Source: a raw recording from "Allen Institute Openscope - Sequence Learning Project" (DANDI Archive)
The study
Head-fixed mice passively watch three 2 s natural movie clips (A, B, C) while two-photon microscopy images four visual cortical areas at two depths each. It asks whether cortical neurons come to predict a learned sequence, and whether this is common to several areas.

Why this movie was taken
It is one of many routine recordings, not chosen for its content. Awake male mouse 680787 (102 days; Cux2-CreERT2;Camk2a-tTA;Ai93 GCaMP6f) had two earlier training sessions; here, 54 min into a session, random order follows 500 A-B-C repeats. Anteromedial visual cortex (AM), 163 µm deep; GCaMP6f in upper-layer excitatory neurons brightens when a cell fires. Left: fluorescence. Right: same field as dF/F against each pixel's clip median, 0% black to +35% white; flickering speckle is noise. 142 frames, about 0.42 s apart, 0 to 59.26 s, each averaging 4 raw frames, so fast events blur. Pixels 1.17 µm; motion-corrected, cropped, shrunk, smoothed. Onsets (s): A 12.8, 34.8, 42.8, 52.8; B 0.8, 6.8, 8.8, 10.8, 14.8, 16.8, 18.8, 28.8, 30.8, 32.8, 36.8, 38.8, 48.8, 50.8, 58.8; C -1.2, 4.8, 20.8, 40.8, 46.8, 56.8; grey 2.8, 22.8, 24.8, 26.8, 44.8, 54.8. Running speed is 0 throughout.

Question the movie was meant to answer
Which cells, if any, change in brightness, when, and is there any relation to the clips or grey screen?

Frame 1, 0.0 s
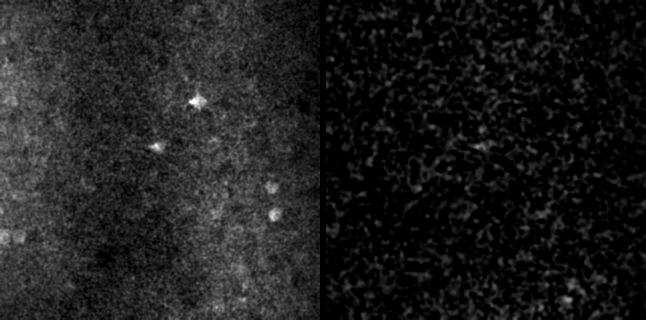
This is a patch of upper-layer anteromedial cortex, a higher visual area, in an awake mouse sitting still. Its excitatory neurons receive input from primary visual cortex, other cortical areas and thalamus, and excite one another while local inhibitory cells, unlabelled here, keep firing sparse. When a labelled neuron spikes, calcium enters through voltage-gated channels and binds GCaMP6f, which brightens within tens to hundreds of milliseconds and fades over roughly a second or less as calcium is pumped out. After 500 A-B-C repeats, random order breaks the learned sequence, so the recording can probe whether cells follow a particular clip, grey screen or a violated expectation.

Clip C has been on for 1.2 s, and the population looks close to its baseline. Two compact somata near the middle, a pair to one side and a dimmer pair at the opposite edge stand out from diffuse fluorescence, probably neuropil and out-of-focus cells. Their steady brightness may reflect indicator level or resting calcium as much as firing. In dF/F, only the dimmer central cell and a small spot far below it rise slightly above the speckle, perhaps weak or decaying calcium signals; one frame cannot tie either to C. The darker band is probably shadowed by an overlying vessel.

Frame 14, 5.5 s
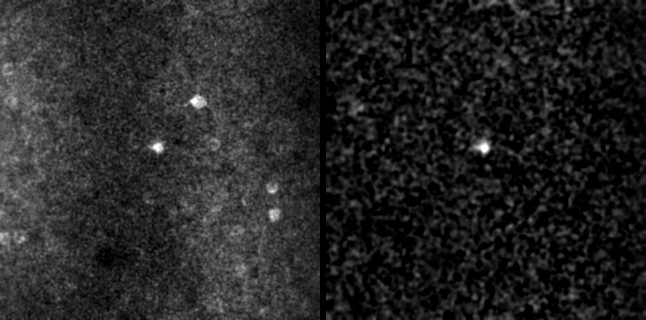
Two neurons fire here with very different time courses, while most of their neighbours stay quiet. A cell at the field edge, barely visible before, flares at 0.8 s as a bright ring, since GCaMP6f is mostly kept out of the nucleus, and is back to baseline by 1.7 s. That fits one short burst, but it falls right at the C-to-B switch, so late C, B onset and chance remain open.

The dimmer central cell fires two bursts. The first lifts its soma by about 40% at 1.3 s, 0.5 s into B, with faint signal along its dendrites, and is half gone by 2.5 s. The second appears at 2.9 s, as B gives way to grey: the soma brightens again and a long dendrite lights up, probably because back-propagating spikes open calcium channels along it. The soma peaks near 60% at 3.4 s, so some spikes came without a clip on screen. It then decays steadily into C, so its glow at 5.5 s is leftover calcium, neither a response to C nor evidence against one. Clip offset or ongoing internal drive could explain the second burst.

A lower-edge soma flares for one frame at 5.0 s, too early in C for a clear response. The neuropil, the mesh of axons and dendrites, dims by about 2% during the central cell's bursts and is about 2% above its usual level by 5.5 s. The brighter central cell hardly changes, so its brightness probably reflects indicator level or steady calcium.

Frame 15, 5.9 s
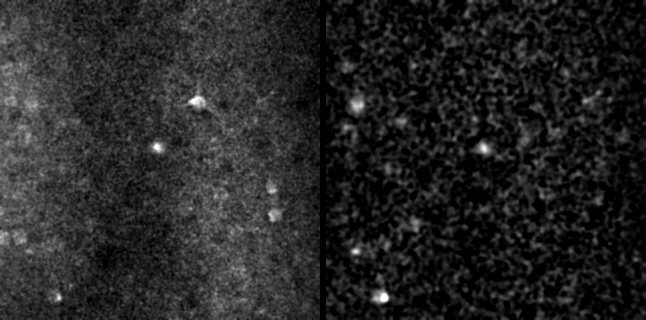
Several small structures brighten together 1.1 s into clip C, while calcium in the surrounding neuropil is also high. A compact spot in the lower corner and a soma-sized patch near the field edge rise most clearly in dF/F, with a smaller spot between them and fainter patches elsewhere. The whole field is about 2.4% above its usual level, a lift that began by 5.0 s, only 0.2 s into C. The silent cells, such as the faint ring beside the central pair and the paired somata, keep their usual brightness, so a shift of the tissue in depth is unlikely to have brought these structures into view. Weak firing by a few cells on top of raised neuropil input is more likely, perhaps with arousal as a shared cause, although nothing here reports the animal's state.

The dimmer central cell stays on the same smooth decline as in the preceding frames, as expected if it is clearing calcium without much new firing. One shared rise that starts almost with the clip cannot show a response to C, so the spots would need to recur in other C presentations.

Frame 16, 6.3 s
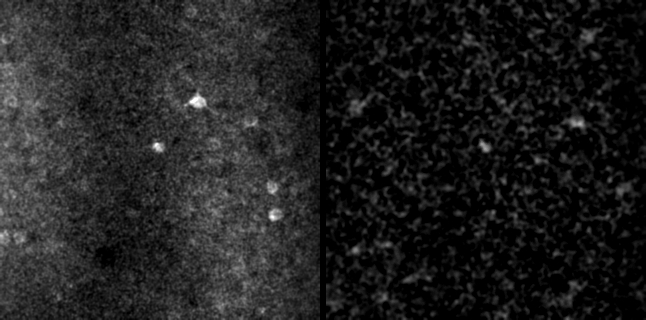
The brief co-activity ends here: the lower-corner spot and the field-edge patch fade almost completely within 0.4 s, and the field-wide neuropil lift falls by more than half. GCaMP6f can decay nearly that fast after a few spikes, and the silent cells keep the same outlines and brightness as before, so calcium clearance explains the fade better than a change of focus.

The dimmer central cell drops to a weak dF/F signal 1.5 s into C. It has lost calcium at an almost constant fractional rate since its peak in grey, halving in roughly a second, which fits clearance after a large burst with little new firing. Its slower fade beside the small spots probably reflects a larger spike load. A small soma-like spot beyond the brighter central cell is newly raised by about 15%. It could be a modest burst late in C, and a single frame cannot tie it to the clip.

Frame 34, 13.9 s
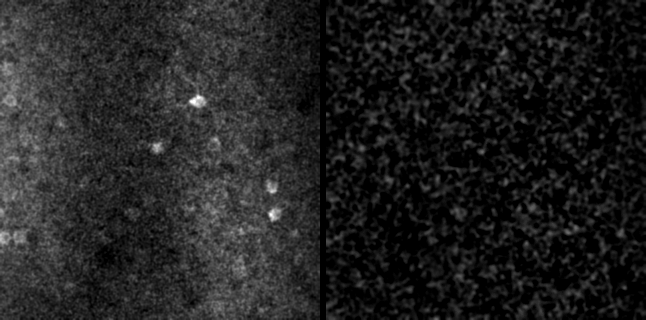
Individual neurons fire briefly across three consecutive B clips, but the population does not respond each time B starts. The dimmer central cell falls to baseline by about 7.6 s and stays near it through 11.3 s. It then brightens by about 30% at 12.2 s, 1.4 s into the third B, and has lost half of this by 12.6 s, before A begins. By 13.9 s, 1.1 s into A, it is back near baseline, so calcium from a short burst was cleared in little over a second. It also fired early in the B at 0.8 s, yet shows no comparable rise in the first two repeats here, so any drive from B is unreliable. Anticipation of A cannot be inferred from one event.

A cell cut by the field edge flares for one frame at 7.1 s, 0.3 s into B. A small spot at the lower edge brightens at 7.6 s and weakly at 10.1 s, both during B. The soma-sized patch that rose at 5.9 s in C rises again from 7.6 to 8.4 s, in B, so it is probably a real cell that fires in both clips. Another soma, beyond the brighter central cell, rises at 8.8 s, at the switch between B clips. These cells act at different delays, which fits ongoing drive better than a shared response to B.

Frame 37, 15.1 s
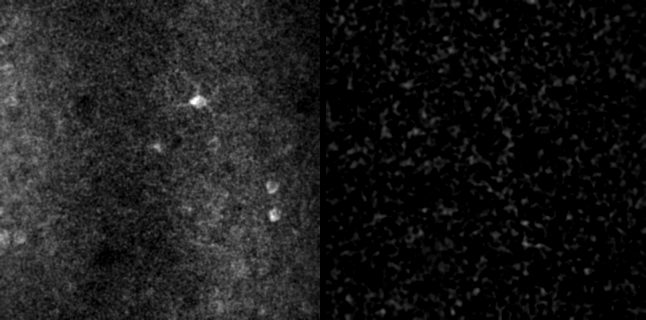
No labelled neuron shows a clear calcium transient through the second half of clip A or in the first 0.3 s of B. The dimmer central cell goes on dimming slightly, from a few percent above its usual level at 13.9 s to about 6% below by 15.1 s, so its burst at 12.2 s did not continue into A and it is still clearing the last of its calcium. The switch to B recruits no visible cells, although this early frame could miss a late or weak response.

The dF/F background falls across the whole field by 15.1 s, by about 2% of the fluorescence since 13.9 s. The silent cells, including the paired somata and the brighter central cell, keep their outlines and brightness, so the tissue has probably not moved in depth. Reduced calcium in the neuropil is the more likely source, as local axons and dendrites carry less activity. The fall spans the later part of A and the start of B, and a similar drift occurred in the first B and grey, so it cannot be assigned to a clip.

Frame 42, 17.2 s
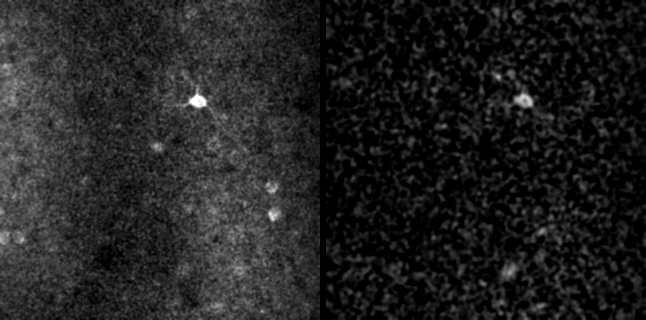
The brighter central cell probably fires a burst about 0.4 s after a B clip begins, following a quiet stretch through most of the preceding B. From 15.1 to 16.8 s no soma rises clearly above the dF/F noise. By 17.2 s this cell brightens by about 14%, strongest around its rim as expected for GCaMP6f largely excluded from the nucleus, and thin dendrites stand out around it, including a long one extending away. Back-propagating spikes could carry calcium into those dendrites. So its steady glow, which may reflect indicator level or resting calcium, does not mean it is inactive.

A soft patch near the lower edge also rises, and fluorescence lifts by about 1.4% across the field, after sitting about 1% low, probably from neuropil activity. The silent cells keep their usual outlines and brightness, so a depth shift is unlikely to explain this. One cell, one patch and the neuropil therefore rise together early in B. The previous B onset at 14.8 s produced no such change, so a reliable response to B is not supported.

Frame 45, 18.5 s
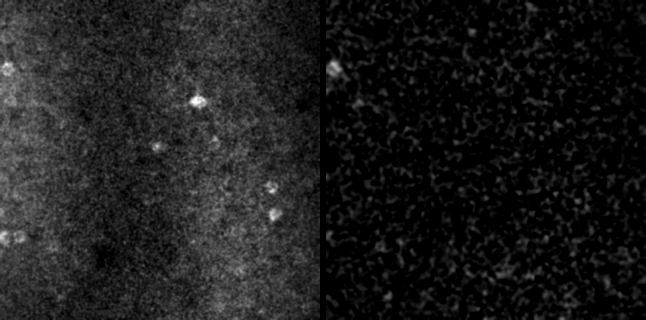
The brighter central cell's burst is short: its rise drops from about 14% to 6% by 17.7 s, mostly over the upper soma and the base of a process, and is nearly at baseline by 18.1 s while the same B clip still plays. The long dendrite fades too, while the soma and a short process stay visible. Calcium clearance after a few spikes explains this, as halving within 0.4 s is within the range of GCaMP6f and the silent cells do not change. The lower patch fades more slowly, staying raised at 17.7 s and weakly at 18.1 s, so it does not simply follow the central cell.

At 18.5 s, a soma at the opposite edge brightens by about 18% as a ring, 1.7 s into B and before the next onset, while other cells at that edge stay at baseline, so this cell probably fired. Different neurons thus act early and late in one B clip, with no shared response and no evidence yet of clip preference.

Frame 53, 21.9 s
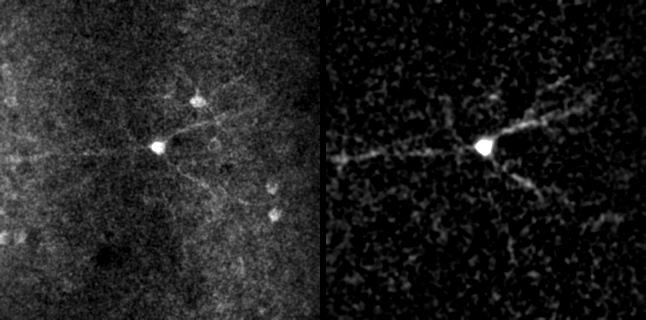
The dimmer central cell fires a strong burst 1.1 s into clip C, with its most extensive dendritic signal so far. At 21.4 s its soma is at baseline; by 21.9 s it is up by nearly 50% and long dendrites stand out on both sides, one reaching the field edge. Back-propagating spikes probably open calcium channels along the dendrites, although local synaptic input could add to this. The silent cells keep their usual outlines and brightness, so focus is unlikely to have exposed the branches. The cell's earlier bursts in B and at the switch to grey still argue against simple C preference.

The population is quiet through most of the preceding B, and the edge ring cell is back near baseline by 18.9 s. A soma beyond the brighter central cell, the one that rose at 8.8 s between two B clips, rises again at 20.6 s, about when B gives way to C, and strengthens to about 50% by 21.4 s. That start is too early for a clear C response. It falls almost to baseline by 21.9 s, much faster than the dimmer central cell cleared its earlier bursts, so neurons here probably differ in spike load or calcium handling.

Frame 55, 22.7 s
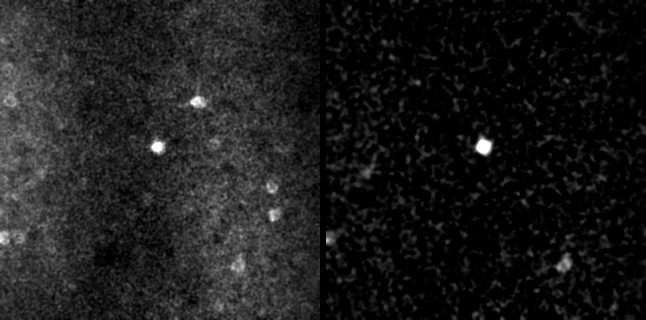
The usually dimmer central neuron keeps its soma loaded with calcium to the end of clip C, while the signal in its dendrites disappears. At 22.3 s the soma reaches its peak, about 55% above its usual level, yet only the stretches of dendrite near it remain visible, and by 22.7 s none of the branches stand out while the soma has only begun to decline, to about 46%. Thin dendrites have more membrane relative to volume, so they generally clear calcium faster than somata. The further small rise by 22.3 s suggests some spikes after 21.9 s. The silent cells, including the paired somata, keep their usual brightness, so the branches are probably losing calcium rather than focus.

A soma toward the lower edge brightens at 22.7 s, and one cell of the pair at the opposite edge rises by about 15%. Either could be firing late in C. Grey begins only at 22.8 s, so these changes are not responses to it, although the averaged frame lies close to that switch.

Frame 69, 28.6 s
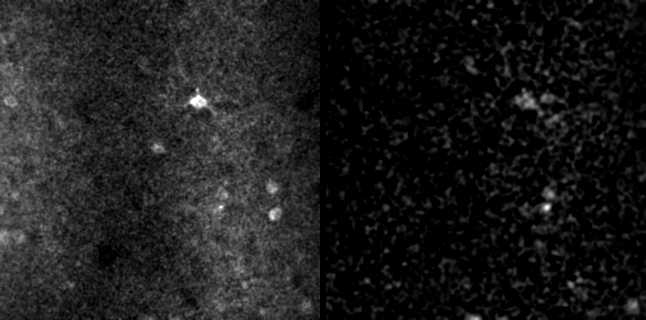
The network quiets through six seconds of grey after one edge cell fires and the dimmer central cell clears the calcium left from its burst in C. The cell of the opposite edge pair that had begun to rise at 22.7 s, late in C, is up by about 40% at 23.1 s, 0.3 s into grey, and almost back to baseline by 23.5 s. Its rise began before grey, so grey is an unlikely trigger. The central soma fades steadily, is faint by 24.8 s and reaches baseline by 25.6 s. It fired as the first grey began but only decays here, so grey or clip offset does not reliably drive it. Cortex with no clip on screen still receives ongoing recurrent input, yet 25.6 and 26.5 s show no clear somatic transient.

A soma-sized patch near the edge pair rises weakly at 27.7 s and remains at 28.6 s, joined by a brighter compact spot beside it, perhaps a process or small part of a cell. At 28.6 s the brighter central cell also rises by about 10%, with faint signal in its processes, and spots appear at the lower edge and corner. All this precedes B at 28.8 s, so it does not begin as a response to B, and the silent cells keep their outlines. It is probably spontaneous firing that several cells share.

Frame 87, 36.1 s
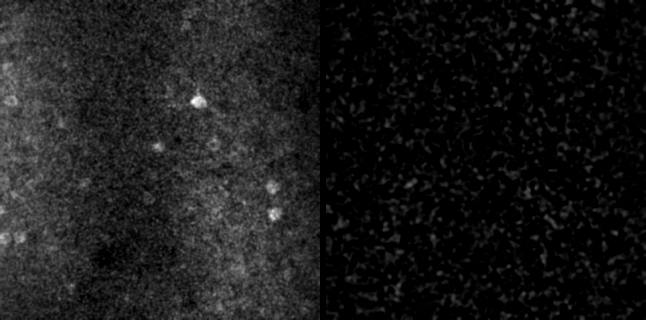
The brighter central cell fires its strongest burst so far: at 29.0 s, 0.2 s into B, its soma is up by about 18% and dendrites radiate from it on all sides, probably carrying back-propagating spikes. Its rise was already visible at 28.6 s in grey, so B cannot have started it, though the clip could have added to it. The dendrites are gone by 29.4 s, while the soma is still up by 13% and fades to near baseline by 30.3 s. This is the same order of clearance as in the dimmer central cell. An edge soma and a corner soma flare with it at 29.0 s, the patch near the edge pair peaks at 29.8 s, and a soma beside that pair flares for one frame at 30.7 s, late in the same B.

Then comes one of the quietest stretches, through two more B clips. Both central cells stay near baseline from 31.1 s, and only faint patches appear at 32.8 and 33.6 s, so neither B onset visibly recruits this population, although most single spikes would be missed. The quiet ends in A, when the lower-corner spot that rose at 5.9 s in C rises again at 35.3 to 35.7 s, 0.5 to 0.9 s after onset. It therefore fires in both clips. By 36.1 s no cell is clearly active.

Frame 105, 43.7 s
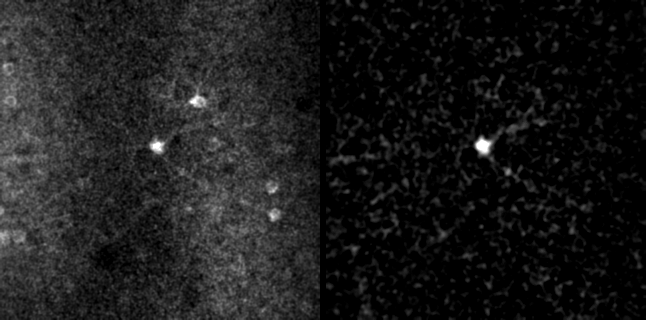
The dimmer central cell fires another strong burst after the network's quiet spell. At 42.4 s, 1.6 s into C, its soma is at baseline. It first rises, by about 14%, at 42.9 s, just as C gives way to A, holds there at 43.3 s, and reaches nearly 40% at 43.7 s, 0.9 s into A. Calcium signal then extends along its dendrites, one with a brighter bead, perhaps a local swelling. So firing probably began weakly around the switch and intensified during A. The silent cells do not change, so focus does not explain the branches.

The previous A brought no rise at 1.3 s, and the cell has fired in B and C before, so A does not drive it reliably. B-C-A also keeps the learned order, which argues against violated expectation as the trigger.

One cell of the opposite edge pair, silent until now, fires at 39.1 s: it is up by about 34%, 0.3 s into B, and nearly back to baseline by 39.9 s. Seven B onsets since 8 s had brought no such rise, so a B response is unlikely. A lower-edge soma brightens at 38.7 s, late in the B before, and is gone by 39.1 s, probably a brief burst. A corner cell flares at 40.3 to 40.8 s, and a small lower spot at 41.2 to 41.6 s is too faint to interpret.

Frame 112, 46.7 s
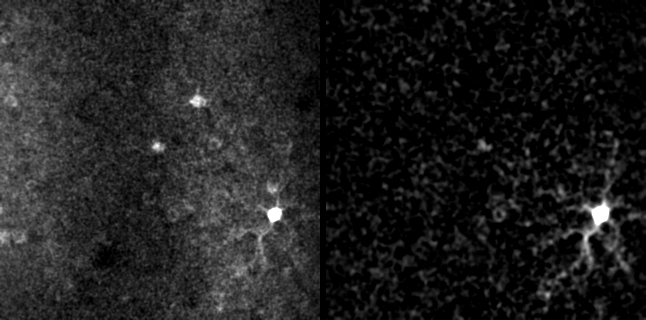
One of the paired somata near the field edge, silent until now, fires the most dramatic burst so far: it is at baseline at 46.2 s, 1.4 s into grey, and by 46.7 s its soma is up by more than a third and a branching dendritic arbor lights up around it. Back-propagating spikes probably carry calcium into these branches. Its paired neighbour barely changes, so this is one cell's firing rather than a shared input to the pair or a focus shift. C starts at 46.8 s, so a response to C is unlikely, although the averaged frame may touch its onset. Earlier grey periods and C onsets brought no similar burst.

Meanwhile the dimmer central cell fires again at 44.6 s, 1.8 s into A, when its soma reaches nearly 50% and its dendrites reappear faintly, and it then clears its calcium during grey. In the same frame the opposite-pair cell that fired at 39.1 s flares by about 45%. It is almost at baseline by 45.4 s and fires again more weakly at 45.8 s, 1.0 s into grey. Three fainter soma-sized patches join it then and are gone by 46.2 s. The silent cells keep their outlines, so this is probably brief co-activity rather than a depth shift.

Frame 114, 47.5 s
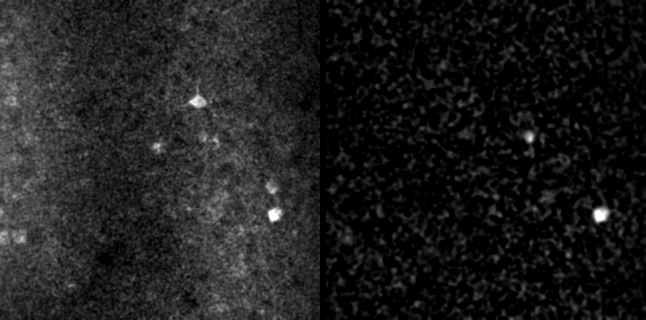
The bursting cell of the edge pair now clears calcium from its dendrites much faster than from its soma. Almost all of its visible arbor is gone by 47.1 s, while the soma holds its full brightness and is only about a quarter lower by 47.5 s, 0.7 s into C. This repeats the pattern seen in both central cells at 22.7 and 29.4 s and fits faster clearance from thin branches. The silent cells do not change, so defocus is unlikely to explain the loss, although a few further spikes may have kept the soma bright at 47.1 s.

At 47.1 s, 0.3 s into C, the recently active cell of the opposite edge pair rises along with a small spot below it and a faint soma below the central pair. The first two are gone or nearly so by 47.5 s. That edge cell also rose in B, late in A and in grey, so C is not its specific drive. By 47.5 s a compact spot flares beside the faint ring cell near the central pair. The same spot rose at 45.8 s in grey, so it is probably a real structure that fires repeatedly rather than one passing through focus.

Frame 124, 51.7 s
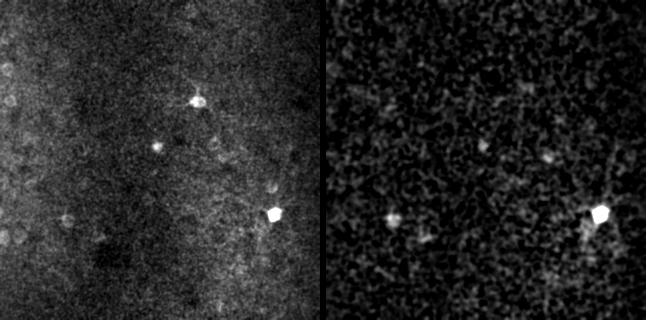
The network again passes activity from one neuron to another rather than answering each clip together. As the bursting cell of the edge pair clears its calcium, its silent partner fires: at 47.9 s, 1.1 s into C, the partner is up by about 29% while the first cell is down to 14%, and both are close to baseline by 48.8 s. They thus fired about a second apart, so they share little immediate drive. In the first B, a soma at the opposite edge flares at 49.6 s, and another low in the field at 50.0 s, 1.2 s into the clip, each lasting about one or two frames.

The dimmer central cell brightens by about 26% at 50.9 s, 0.1 s into the second B. It had already risen weakly at 50.0 s, so this probably began before a response to that clip could build up, and it has partly faded by 51.7 s. The same edge-pair cell starts to rise at 51.3 s, 0.5 s into B, and is back to 35% at 51.7 s, with nearby dendrites visible again. Its first burst came in grey and this one in B, which argues for ongoing drive over clip preference. A ring-like soma across the field also rises, and fluorescence is about 2.7% above its usual level across the field, probably from neuropil activity, since the silent cells keep their outlines.

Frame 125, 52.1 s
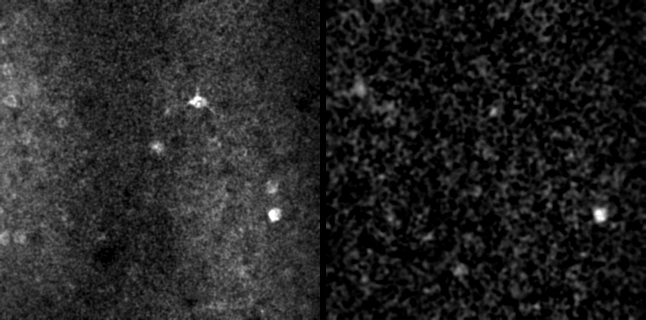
The edge-pair cell's second burst is already ending 1.3 s into B. Its soma drops from about 35% to 23% within 0.4 s, and its nearby dendritic signal disappears first, as it did after the burst in grey. That earlier burst held full brightness for two frames before falling, and its arbor was much more extensive, so this time the cell probably fired for a shorter time or with fewer spikes. Its partner, which fired after the first burst, shows no dF/F rise now.

The dimmer central cell goes on fading toward baseline. The ring-like soma across the field is gone in the same step, after a single bright frame, and weak spots appear between the central cells, near the opposite edge and lower in the field. The silent cells keep their outlines and brightness, so a depth shift is not needed to explain these changes. The field-wide lift persists, still about 2% above the usual level, so it has now lasted from 51.3 s through most of this B. The neuropil probably carries shared input here. The weak spots sit on this raised background, and so are not secure evidence of firing or of a late response to B.

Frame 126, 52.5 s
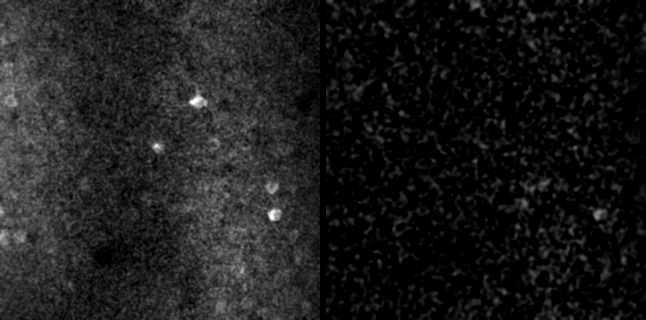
The edge-pair cell has nearly finished clearing the calcium from its second burst, 1.7 s into B and with no sign of renewed spiking. Its soma falls from 35% to 23% to 11% in steps of 0.4 s. After the burst in grey it fell from 35% to 27% to 14% over the same time once the plateau ended, so the cell clears calcium at about the same rate in both. What differs is the start: the first burst held its peak about 0.4 s longer and filled more of the dendrites, which fits more spikes then, with similar calcium pumping.

The weak spots seen at 52.1 s are gone and the field returns to its usual brightness, ending a lift of about a second. The inactive cells keep their outlines, so the neuropil has probably quietened rather than the tissue moved. Faint patches between the central and edge cells barely exceed the noise. No cell fires clearly late in this B, before A begins at 52.8 s.

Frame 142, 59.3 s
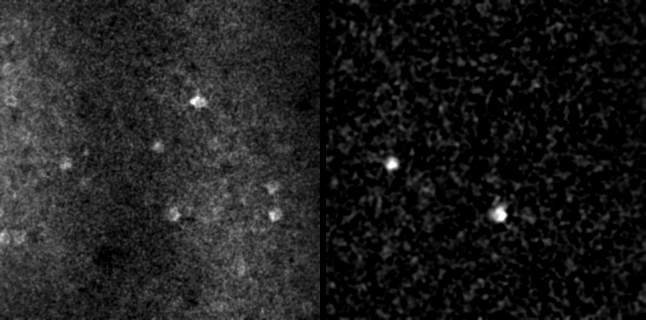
Activity passes to a different set of neurons, again one or a few at a time. The brighter central cell fires first, up by about 15% at 53.0 s, 0.2 s into A. Then the recently active cell of the opposite edge pair fires twice: it is up by nearly 50% at 54.6 s, 1.8 s into A, close to baseline at 55.1 and 55.5 s, and up again by over 40% at 55.9 s, 1.1 s into grey. The same cell fired at almost the same two delays at 44.6 and 45.8 s, also in A followed by grey. That is the best hint of a clip relation here. However, it was silent in the two earlier A clips, which B followed, and it also fired in B and C, so excitability that rose late in the movie could explain it.

A soma beside the other edge pair then shows the largest relative rise of the movie, over 60% at 56.3 s, late in grey, and fires again at 58.4 s in C. A soma below the central pair flares at 56.7 s, before C, and fades. A soma in the darker band flares at 58.0 s, 1.2 s into C, and is nearly at baseline by 58.8 s. At 59.3 s, 0.5 s into B, these last two brighten together. Earlier B onsets did not recruit them. The dimmer central cell stays quiet. The movie thus ends with sparse, staggered firing and no reliable response to a clip, grey or sequence.

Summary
Upper-layer excitatory neurons in AM combine visual, cortical and thalamic input with recurrent excitation, while inhibition generally keeps their firing sparse. Spikes admit calcium, which brightens GCaMP6f until it is cleared. In this stationary, awake mouse, activity passed between one or a few cells, with quiet stretches such as 31.1 to 34.9 s. The usually dimmer central cell was most active, with bursts at 1.3, 2.9, 12.2, 21.9, 42.9 to 44.6 and 50.9 s. The brighter central cell fired at 17.2, 29.0 (its strongest burst, begun at 28.6 s) and 53.0 s. One edge-pair cell burst at 46.7 s with a visible dendritic arbor and again at 51.7 s, and its partner fired at 47.9 s. One cell of the opposite pair fired at 23.1 s, the other six times from 39.1 s on. A soma beside the edge pair rose by over 60% at 56.3 s. Inactive cells kept their outlines throughout, so depth shifts explain little of this. Most single spikes and pairs are probably missed in this mouse line at fields this wide [PMC8060029].

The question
The movie partly answers it. Several cells clearly change, but none follows a clip or grey reliably. The dimmer central cell fired in B, C and A and as grey began, the brighter one in B, in A and from the end of grey, and the edge-pair cell in grey and B, each silent in many repeats. Somewhat more onsets fell in C, but one C had almost none. The best hint is the opposite-pair cell, which fired 1.8 s into A and again 1.0 to 1.1 s into grey both times grey followed A (44.6 and 45.8 s; 54.6 and 55.9 s). It was silent in the two As followed by B, and also fired in B (39.1 s) and C (47.1 s). With four A onsets and averaged frames, weak tuning or sequence effects cannot be excluded.

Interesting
First, dendrites lit up with somatic bursts in three cells (1.3, 2.9, 21.9, 29.0, 43.7, 46.7 and 51.7 s) and dimmed within about 0.8 s, while the soma stayed bright at 22.7, 29.4 and 47.1 s. Back-propagating spikes and faster clearance in thin branches could explain this. I am fairly sure of the order, because inactive cells did not change focus. Fast volumetric imaging of single cells with a calcium-independent label would test the cause.

Second, the opposite-pair cell's repeated timing may be real tuning to late A. In two earlier sessions of this mouse, what appears to be the same cell fired in 4 of 22 A presentations and none of 36 others. Pooled with this movie, it fired late in 5 of 26 As and late in none of 61 other presentations. It did not repeat the second burst when grey followed A in those sessions. A response to the missing B after learning is only a guess. My confidence is low, as the test was chosen after seeing the events. Averaging all A presentations, split by what follows, would test it.

Third, fluorescence across the field rose slowly by 1 to 3% at 5.0 to 5.9, 17.2 and 51.3 to 52.1 s. Shared neuropil input or arousal is more likely than depth movement, and in V1 neuropil fluctuations are highly coherent over at least 200 µm [PMC5519560]. Pupil and body video could separate the causes.

